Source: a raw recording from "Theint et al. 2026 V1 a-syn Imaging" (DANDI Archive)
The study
Lewy body dementias involve alpha-synuclein aggregates in cortical neurons and impaired visual perception. The authors inject alpha-synuclein pre-formed fibrils, which seed aggregates, or a control solution into primary visual cortex (V1) of Thy1-jRGECO1a mice, then image awake mice through a cranial window over the following months.

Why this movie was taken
It is one of many recordings made to compare spontaneous and visually evoked activity; it was not chosen for what it shows and may be uneventful. The awake, head-fixed mouse views drifting gratings 6 months after injection; whether it got fibrils or control is not stated. Two-photon imaging of upper-layer V1; jRGECO1a brightens in neurons and their processes when they fire and does not report aggregates. Left: fluorescence. Right: same field, dF/F against each pixel's 30th percentile in the clip, black 0% to white +64%; its fine flickering grain is photon noise. Pixels 1.1 µm. Imaged at 10 Hz, 4 raw frames averaged per frame (0.4 s); 150 frames, 0 to 59.6 s, an excerpt. By protocol each grating (8 directions) lasts 1 s with 3 s gray between; onsets and directions are unknown. Rigidly aligned; motion in depth and bleaching uncorrected.

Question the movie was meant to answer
Which parts of the field, if any, change in fluorescence while gratings are shown, when, and how strongly?

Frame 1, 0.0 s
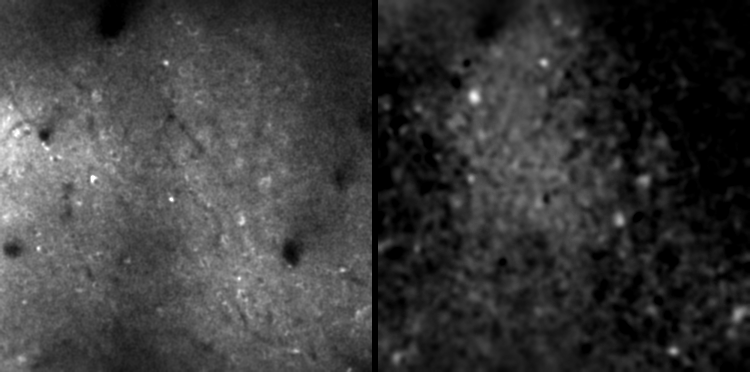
The tissue is upper-layer visual cortex, where pyramidal cell bodies sit in a dense felt of dendrites and axons, the neuropil. Spikes open voltage-gated calcium channels, and jRGECO1a brightens as it binds the incoming calcium. In anaesthetised Thy1-jRGECO1a mice the signal halves within about 0.11 to 0.18 s after a response [PMC6181368], so each 0.4 s frame shows mainly the firing within it rather than single spikes. In mouse V1 generally, neurons preferring different directions are intermingled, so a grating should recruit scattered cells, with shared input, arousal and running adding broader neuropil signals. The experiment asks whether seeded alpha-synuclein alters this activity; the indicator cannot show the aggregates, and this animal's treatment is unknown.

Many somata appear as faint rings, because the indicator is largely kept out of the nucleus. The small bright puncta among them are probably lysosomes holding jRGECO1a that no longer responds to calcium, as described in mouse V1 neurons [PMC4846379]. Blood vessels, which lack indicator, leave dark holes and lines.

At this moment activity is sparse: a few compact, roughly soma-sized spots stand well above baseline, probably neurons that have just fired. A broad swath of neuropil around two of them is modestly raised, while a neighbouring region sits near or below its baseline. That could be regional synaptic and dendritic activity, but a focal depth slightly different from the one that sets the baseline would also produce it, and one frame cannot link either to a grating.

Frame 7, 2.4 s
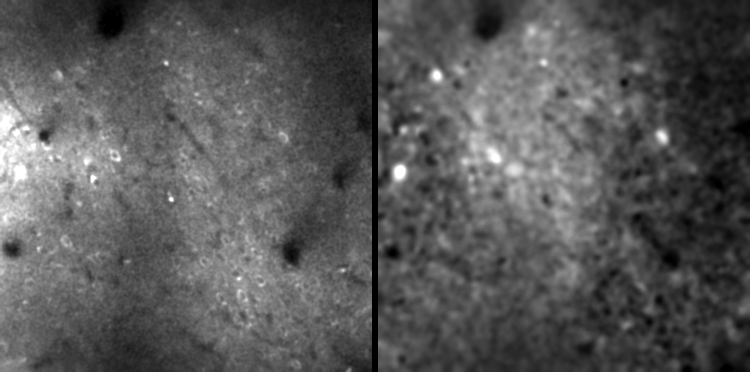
A scattered group of neurons has just fired nearly together, on top of a slower rise in the surrounding neuropil. The soma that was brightest at the start faded within about 0.8 s, as expected when calcium is cleared after a short burst. Signal across the field was lowest at 0.8 s, then climbed by about a fifth over the next 1.6 s, most strongly in the same broad swath as before. At 2.4 s four or five widely spaced somata jump well above baseline within one frame, the brightest reaching the +64% ceiling; two show as clear rings, confirming indicator-filled cytoplasm. A different soma had flashed briefly at 1.6 s.

Scattered co-activation fits a grating driving intermingled neurons with shared tuning, but a spontaneous or arousal-linked event would look similar. The neuropil rise is probably at least partly real activity: the bright, calcium-insensitive puncta show no matching overall gain. Small depth movements may still distort it.

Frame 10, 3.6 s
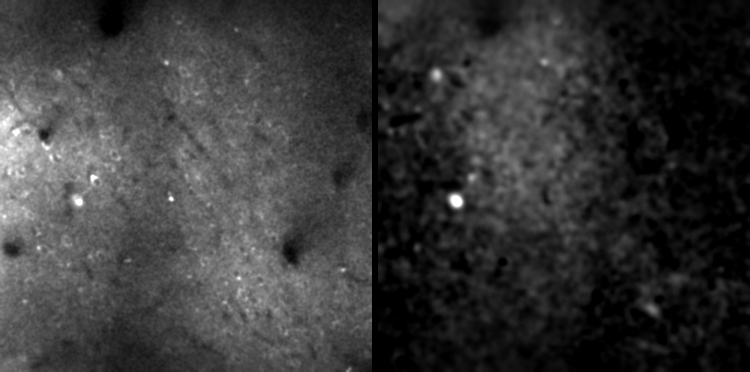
The co-active group recruits a few more neurons and then falls quiet, and one different cell fires as it ends. At 2.8 s two new somata reach the ceiling and a weakly active neighbour brightens, while one of the first group is already dimming, so the cells join at staggered times. By 3.2 s most are near baseline. The upper-left neuron stays bright until then and fades by 3.6 s, probably because it kept spiking longer. A soma that was only faintly raised at 3.2 s is at the ceiling by 3.6 s, so its burst came after the group's.

An episode of about a second fits one grating's duration, but a spontaneous event remains possible.

Neuropil signal falls by about a tenth across the field from 2.8 to 3.6 s, persisting weakly in the same broad swath. Reduced input is the likelier cause, since the calcium-insensitive puncta do not dim with it, though a small depth movement may add. The two new cells vanish within 0.4 s, which this fast indicator allows: in anaesthetised mice of this kind its signal halves in under 0.2 s [PMC6181368]. Their bursts were therefore probably brief.

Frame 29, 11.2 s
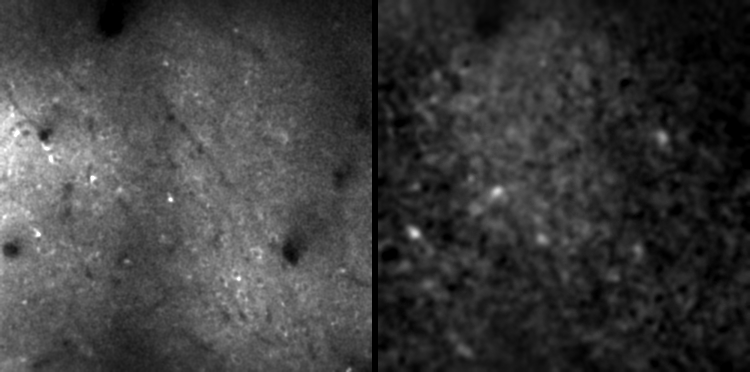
Cortical firing returns in repeated short bouts carried largely by different neurons. The cell that burst at 3.6 s has almost faded by 4.8 s. At 5.2 s several scattered somata brighten at once, two of them strongly, and at 6.8 s another scattered set follows, including cells beside the left vessel and near the right-hand one. By 8.8 s a third group is active; its strongest member, a soma near the top vessel, climbs past the display ceiling at 9.2 s. The 3.6 s cell joins again, but weakly. By 10.0 s most of this group is quiet, one member lingers and another soma fires. A further set peaks at 10.4 to 10.8 s and is fading by 11.2 s.

Changing membership is expected if different directions recruit differently tuned cells. The activity at 6.4 to 6.8 s and at 10.4 to 10.8 s falls 4 and 8 s after the 2.4 to 2.8 s bout, as successive gratings would, while the bouts at 5.2 and 8.8 s do not share that phase and are probably spontaneous or arousal-linked.

From 7.2 to 7.6 s signal falls in both halves of the tissue, more on one side, while a soma at the edge of the darker side still brightens. The calcium-insensitive puncta do not dim with it, so quieter neuropil explains this better than tilt.

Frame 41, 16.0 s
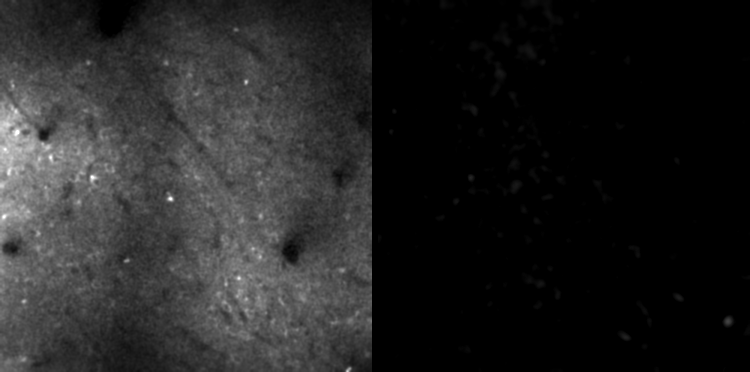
V1 passes from near silence into its richest bout so far, with neurons firing in relay. The previous group fades by 12.0 s, and by 12.8 s only two weak somata stand out. At 13.6 s two neighbouring neurons in the right half and a lower-right pair light up strongly; one of that pair was already faintly raised. By 14.4 s these have dimmed, another neuron reaches the ceiling and neuropil rises by about 15% within one frame across nearly the whole field. At 14.8 s that neuron is still bright and a cell near the lower-right edge joins it; by 15.2 s the first is fading while a separate lower-right set fires.

The neuropil rise comes 12 s after that at 2.4 s, three grating cycles, with one at 10.4 s between, which fits a visual response. Firing at 13.6 s began earlier, so arousal or running may overlap it.

At 16.0 s almost everything drops below baseline, a fall of about a fifth from 14.8 s. Puncta beside the left vessel look dimmer only because the neuropil behind them darkens; their own brightness above it holds. Falling neuropil activity is therefore the main cause. One lower-right soma, active since 14.4 s, remains slightly raised, so it may have kept spiking.

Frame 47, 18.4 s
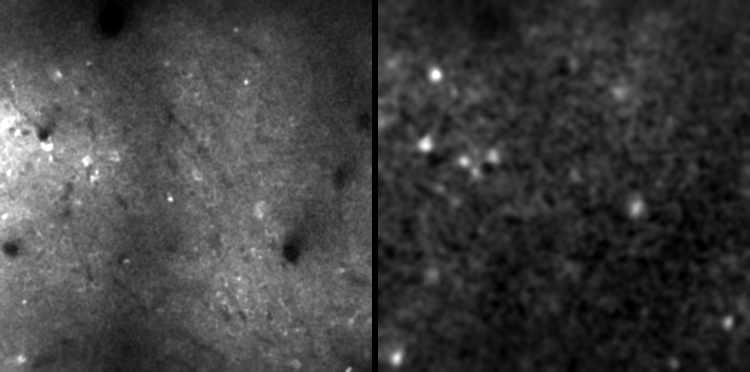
V1 recovers from its dip, fires weakly, falls quiet, then recruits a scattered set of neurons almost at once. The field stays below baseline at 16.4 s, then returns over the next 0.8 s. At 17.2 s neuropil is raised and a few separate somata brighten moderately, fading within about 0.8 s.

At 18.4 s several cells flare together within one frame: one in the upper left, several near the left vessel, one to the left of the right-hand vessel and one in the lower-left corner. The upper-left neuron, and one of the left-vessel cluster, are the same cells that fired at 2.4 s, 16 s earlier. If the eight directions run in a fixed order, 16 s brings back the same orientation drifting the opposite way, so shared orientation tuning could explain the return; one repeat is not proof. Other 2.4 s members stay silent, and new ones join.

The lower-right soma active since 14.4 s is raised again from 16.8 to 18.4 s, as renewed or continuing spiking would produce.

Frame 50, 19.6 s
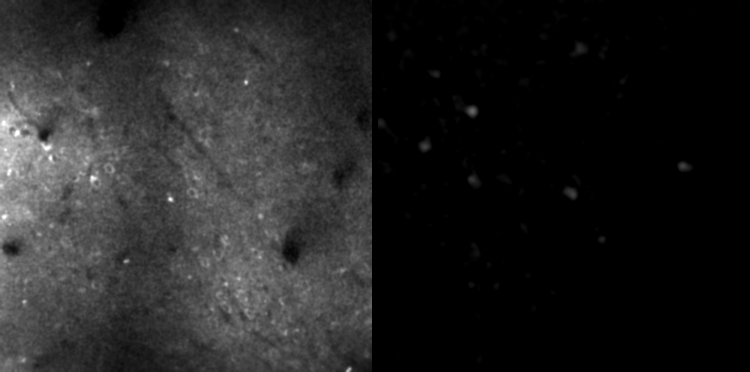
The scattered bout winds down as a relay over about a second, then signal falls by about a sixth across the whole field. At 18.8 s another soma in the cluster right of the left vessel reaches the ceiling, while the cells near the right-hand vessel and in the lower-left corner are already fading. By 19.2 s most of the early cells are dimming, and a mid-field soma and one farther right become clearer. The neuron beside the left vessel fades more slowly, consistent with longer spiking.

At 19.6 s nearly everything is below baseline, yet a few somata stay modestly raised, including one just appearing right of and above that vessel. Resting somatic rings stand out more as the neuropil around them dims, which needs no change of plane, and the calcium-insensitive puncta keep their brightness. I read this collapse mainly as neuropil falling quiet once its shared input ends, which fits the end of a grating response. Stimulus times remain unknown.

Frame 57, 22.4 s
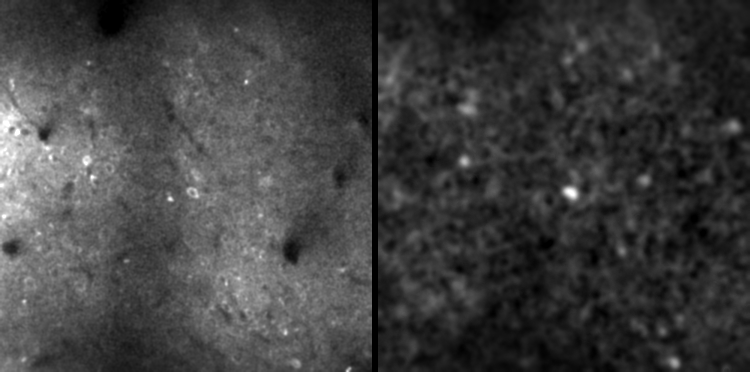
V1 stays mostly quiet for about two seconds, with single neurons firing against a suppressed background, then a new scattered bout begins with a broad neuropil rise. The neuron just appearing at 19.6 s reaches a strong peak at 20.0 s while the field remains below baseline. It has mostly faded by 20.4 s, and by 20.8 s a soma in the left cluster and one in the lower middle are moderately bright. At 21.2 s the left-side cell that burst at 3.6 s fires strongly again. Nearly everything is below baseline at 21.6 s.

At 22.0 s two somata near the right-hand vessel brighten. By 22.4 s a mid-field neuron reaches the ceiling, with weaker cells on the left, at the right edge and in the lower right. The mid-field ring was already visible at 19.6 s, so its increase probably reflects real spiking.

The bout falls 4 s after that at 18.4 s, strengthening the case for grating responses. Field signal climbs by about a quarter in 0.8 s while the calcium-insensitive puncta do not brighten, so depth movement cannot explain the rise. Neuropil in mouse V1 is known to respond to gratings more reliably than single cells do [PMC5519560]; grating-evoked arousal or movement could add to it.

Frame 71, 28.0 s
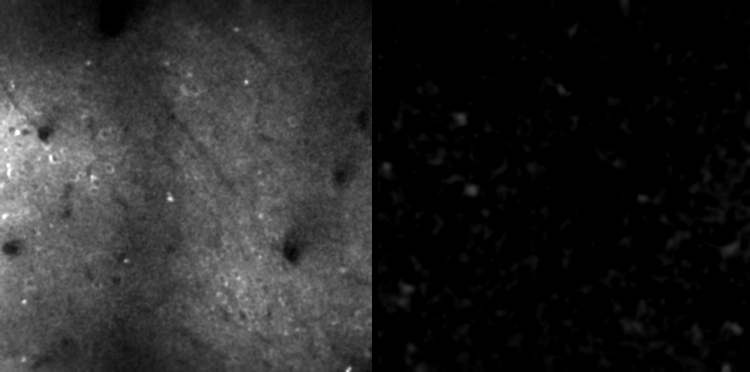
Instead of one brief bout, V1 stays active for nearly four seconds with a changing set of neurons, then quiets, stirs again and collapses. By 23.2 s the mid-field neuron has dimmed, while one near the left vessel, one in the upper right and one left of the right-hand vessel are bright, with weaker cells clustered on the left. The upper-right cell's neighbour is brightest at 24.0 s. At 24.4 s both are raised together with two other left-side cells, and one low in the field, against a dark background, so somatic firing does not depend on raised neuropil. At 25.2 s neuropil rises broadly and a lower-right group brightens moderately.

The upper-right neuron is raised in most frames from 23.2 to 26.0 s, suggesting sustained or repeated spiking.

Much of this activity fills what should be gray periods and is probably spontaneous. At 26.4 to 26.8 s, when the next response is due, neuropil recovers by only about 5%, but a cell near the lower-right edge, the one active from 14.4 to 18.4 s, fires strongly. A weak response is expected if few cells here prefer that direction. At 28.0 s nearly everything is below baseline while the puncta hold their brightness, so activity has fallen.

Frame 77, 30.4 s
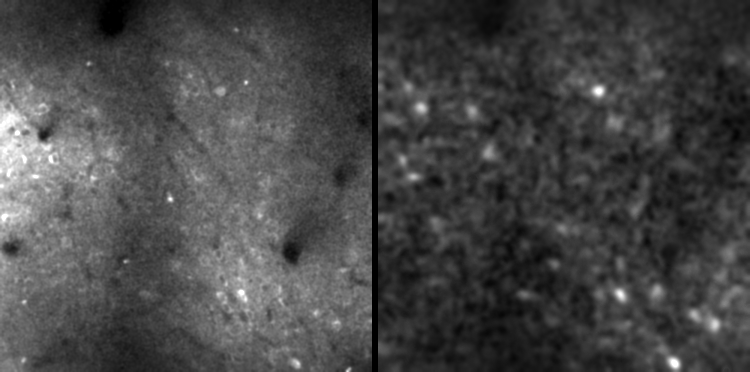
V1 idles for about two seconds with single neurons firing in turn, then recruits a scattered group together. A lower-right soma is raised at 28.4 s and brightest at 28.8 s, even as the rest of the field drops, so it was probably spiking. A soma near the left vessel is raised at 28.4 and 29.2 s but not between; this fast indicator can resolve two short bursts 0.8 s apart. A neuron left of the right-hand vessel peaks at 29.6 s and is gone by 30.0 s, when a lower-left cell is brightest.

At 30.4 s, upper-left, upper-mid and lower-right cells jump within one frame as neuropil rises broadly. The upper-mid neuron and two of the lower-right cells, including the one nearest the lower edge, are the same ones that fired between 14.4 and 15.2 s, 16 s earlier. This bout also falls 8 s after that at 22.4 s. A second group returning after 16 s strengthens the idea that orientation-tuned cells are answering gratings shown in a fixed order of directions, in which 16 s would bring back the same orientation.

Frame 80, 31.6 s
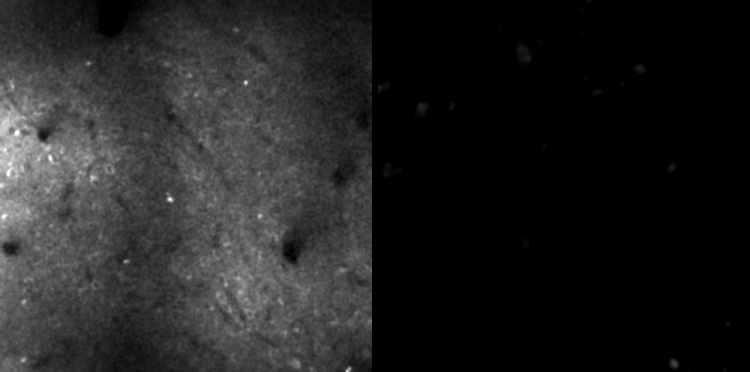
The scattered bout dies away over about a second, each neuron fading on its own schedule, before the whole field falls below baseline. At 30.8 s the upper-mid cell and the lowest lower-right cell remain strong, while the upper-left cells and the pair at the lower right edge are already dimming. A soma beside that pair emerges faintly at 30.8 s, is clearer at 31.2 s and still just visible at 31.6 s, so it probably fired later. The lowest cell also outlasts the collapse, suggesting longer spiking.

The upper-mid cell appeared as a filled disc rather than a ring, perhaps because the plane grazes its cap. It declines from 30.8 through 31.2 s and is no longer distinct at 31.6 s, as calcium clearance predicts. Neuropil falls by nearly a fifth between 30.8 and 32.0 s while the calcium-insensitive puncta stay near their usual brightness, so the rings sharpen mainly because their surroundings darken.

This collapse comes 12 s after that at 19.6 s, each 1.2 s after a bout. That is where a one-second grating response should end, though the 21.6 s dip shows that quiet spells also occur at other times.

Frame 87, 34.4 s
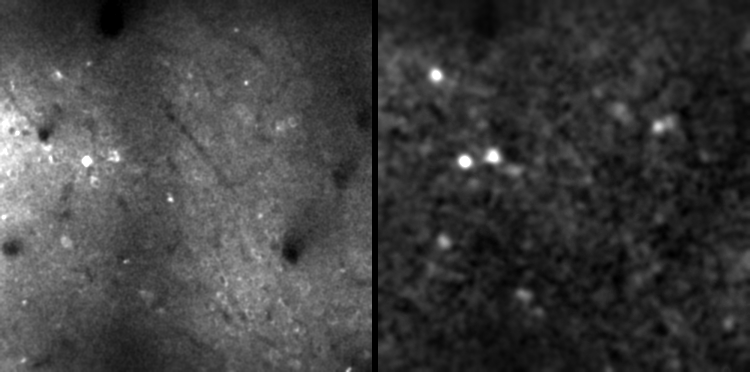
V1 recovers from its trough, fires in a loose relay for over a second, then sharply recruits several neurons at 34.4 s. A lower-right ring-shaped soma is faintly raised while almost everything else is below baseline at 32.0 s and clearer at 32.4 s, so it was probably spiking through the trough. Scattered cells are moderately active at 32.8 s. An upper-right ring bursts past the ceiling at 33.2 s and declines over the next second; by 34.0 s two neighbours on the left are bright.

At 34.4 s that left pair has given way to another pair just above. Stable puncta have not moved, so these are different cells, and the first pair's loss within 0.4 s is what this fast indicator allows after short bursts. The upper-left neuron climbs from weak to ceiling, and the upper-right cell dims as its neighbour brightens.

The set is familiar. The upper-left neuron and one of the bright left pair also fired at 2.4 and 18.4 s, so this is their third appearance at 16 s steps. The upper-right neighbour fired at 2.4 to 2.8 s but not at 18.4 s, so it returns after 32 s. That is what a fixed cycle of eight directions predicts: orientation-tuned cells answer every fourth grating, direction-selective ones every eighth. The pattern makes a visual response the best explanation of this bout.

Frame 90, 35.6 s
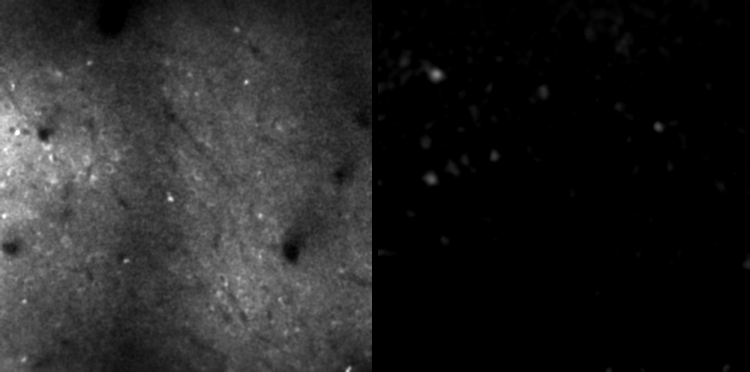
The co-active group adds one late neuron, then fades cell by cell as signal falls across the field. A lower-left soma that was only moderately raised at 34.4 s reaches the ceiling at 34.8 s, while the upper-left cell and the left-side pair are still bright. This late cell also joined late at 2.8 s, 32 s earlier, and was not seen firing at 18.4 s, so it probably prefers one direction of drift, although it fires at other times too. By 35.2 s the pair's left member has nearly gone, but its partner, the upper-left, lower-left and upper-right cells decline more gradually, consistent with bursts of different lengths.

At 35.6 s nearly all neuropil is below baseline. The upper-left cell stays modestly raised, and a weak soma appears below and left of the pair; it may be newly firing. Field signal has dropped by about 15% while the calcium-insensitive puncta barely change, so neuropil quieting, rather than a shift of plane, accounts for most of it.

This collapse comes 4 s after that at 31.6 s and again 1.2 s after a bout. The repetition suggests that the neuropil response ends with each grating, although stimulus timing is not recorded.

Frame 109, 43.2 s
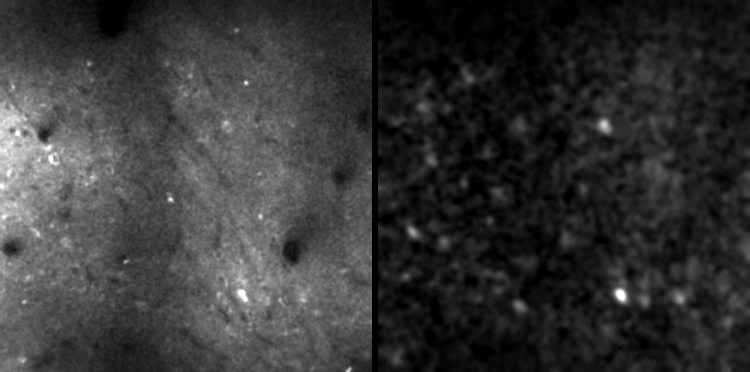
V1 keeps firing in changing sets, and a recognisable group returns outside the grating rhythm. At 36.8 s two upper-right neighbours and a soma beside the left vessel are at or near the ceiling, with a weaker cell to that soma's right. The same four are active together again at 41.6 s, the upper-right pair near the ceiling, and are fading by 42.0 s; the pair is nearly silent between. All four had also been raised together at 24.4 s. The intervals do not match the 4 s cycle, so shared input or mutual connections probably recruit them as a spontaneous ensemble. The left-vessel soma also fires at 39.2 to 39.6 s.

Other cells take turns: two in the right half at 38.0 s, top and left-side cells during a broad neuropil rise at 40.8 s, then a lower-right neuron that is strong at 42.8 and 43.2 s and a mid-field cell that joins at 43.2 s.

Grating-phase responses are weak here. Neuropil hardly changes at 38.4 s and rises only slightly at 42.4 to 42.8 s, while firing at 36.8, 40.8 and 41.6 s falls between. Spontaneous activity therefore makes up much of this stretch, and a grating need not drive many cells in this field.

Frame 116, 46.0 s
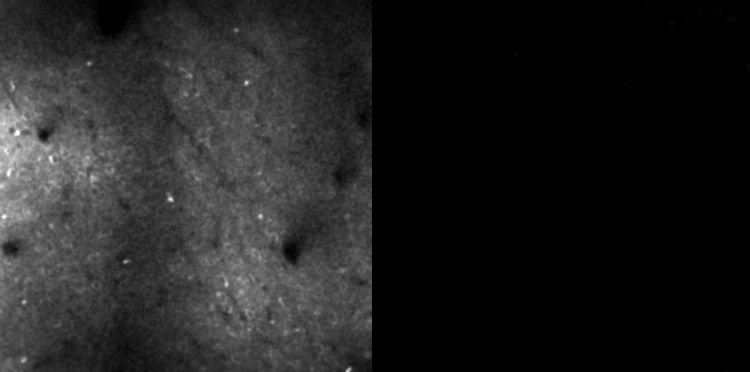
V1's scattered bout ends with neurons firing in ones and twos, and then signal sinks below baseline almost everywhere, about as deep a trough as those at 21.6 and 32.0 s. By 43.6 s the mid-field neuron is fading more gradually than the lower-right one, which drops to less than half within one frame, within reach of this indicator's clearance after a short burst. Both halves of the field dim by about a tenth at 43.6 s; the right only looks spared because it stays nearer its own baseline. A left-side soma brightens at 44.0 s; one left of the right-hand vessel and another in the left cluster follow during a brief neuropil recovery at 44.8 s, and both decay by 45.2 s, probably after short bursts.

At 46.0 s puncta and lower-right somatic rings remain visible. The calcium-insensitive puncta change no more than they do between any two frames, so falling neuropil activity explains the trough better than depth movement, and bleaching is too slow to do so.

The decline at 43.6 s fits the end of a grating response. The deeper one at 46.0 s comes in the gray period, when visual drive is absent and a drop in arousal could quiet the network further.

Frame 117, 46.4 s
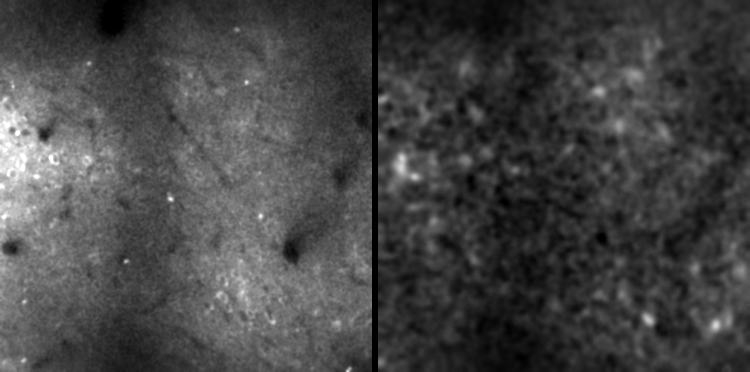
V1's field-wide signal rebounds by about 28% within one frame, from below baseline almost everywhere to modestly raised, the sharpest neuropil rise so far. The calcium-insensitive puncta keep their brightness across the jump, so a return of tissue to the imaging plane does not explain it. Many axons and dendrites have probably been driven at once. Neuropil in mouse V1 is known to answer gratings more reliably than neighbouring cells do, with signals coherent over at least 200 µm [PMC5519560], and this rebound falls 12 s after the bout at 34.4 s, on the 4 s cycle. Arousal evoked by the stimulus could contribute.

Somata join only moderately: two in the lower right, a group in the left cluster and weaker ones in the upper right exceed the general rise, and none reaches the ceiling. Among the weak ones is the upper-mid neuron of 14.4 and 30.4 s, barely raised, so that group's 16 s recurrence is much weaker this time. The mismatch between strong neuropil and few bright cells suggests that shared input need not drive many local somata to fire hard.

The 46.0 s trough was therefore probably a genuine lull before this response.

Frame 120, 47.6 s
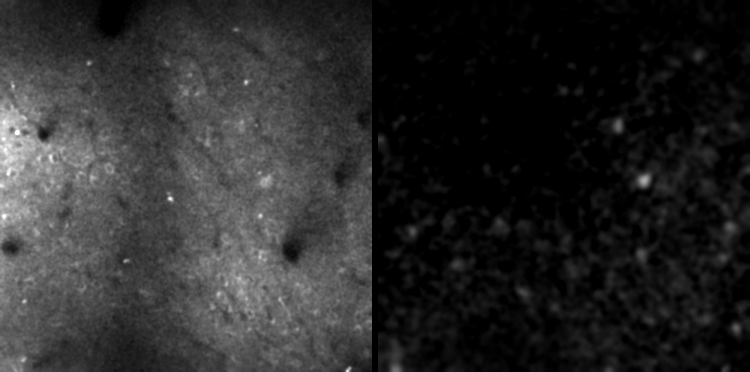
V1's modest co-activation fades to two neurons firing in sequence as signal sinks again, most deeply in the upper-left half. The raised neuropil and several weak somata persist at 46.8 s, then mostly fall by 47.2 s. One upper-right neuron instead strengthens from 46.4 s, peaks at 47.2 s and is dimming at 47.6 s, a rise and decay consistent with a short train of spikes. A second soma, just below and to its right, jumps up at 47.6 s while its surroundings darken. It appears as a filled disc, as it did when it fired at 8.4 s, so the plane probably passes through its cap.

The left group seen at 46.4 s has largely gone by 46.8 s, as brief bursts would be with an indicator this fast. One lower-right cell lasts until 47.2 s, suggesting longer spiking.

The response outlasts the single frame of its onset and ends within about a second, the length of one grating. The darkening comes 1.2 s after the rise and 12 s after the 35.6 s collapse, the same interval as after earlier bouts, which supports a stimulus-locked neuropil response though grating times are unknown.

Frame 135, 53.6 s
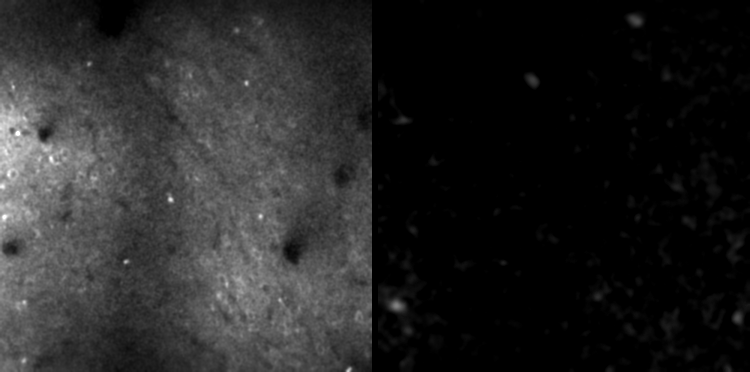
V1 sinks into its deepest field-wide trough, then recruits a tight local group of neurons before falling quiet again. At 48.8 s nearly every pixel is below baseline although rings and the diagonal vessel stay crisp and the calcium-insensitive puncta hold their brightness, so the neuropil itself has gone quiet. Signal partly recovers by 49.6 s, with one soma left of the right-hand vessel raised. At 50.4 s a left-cluster neuron reaches the ceiling, several neighbours and a mid-field cell brighten, and neuropil rises broadly; at 50.8 s the upper-left neuron is at the ceiling too. By 51.6 s the brightest cell has nearly faded, while an upper-left soma and its right-hand neighbour linger weakly.

This group is again familiar. The upper-left neuron and a left-cluster partner have now fired at 2.4, 18.4, 34.4 and 50.4 s, every 16 s, and the ceiling-bright cell at the last three. The soma beside the left vessel fires at 18.4 and 50.4 s but not at 34.4 s, while the upper-right cell of 2.4 and 34.4 s is silent. Cells alternating this way fit opposite drift directions of one orientation, so V1 is very probably answering a repeating grating sequence.

An upper-mid soma raised from 52.0 s persists at 53.6 s as its surroundings darken, probably reflecting continued firing; top-right and lower-left cells join.

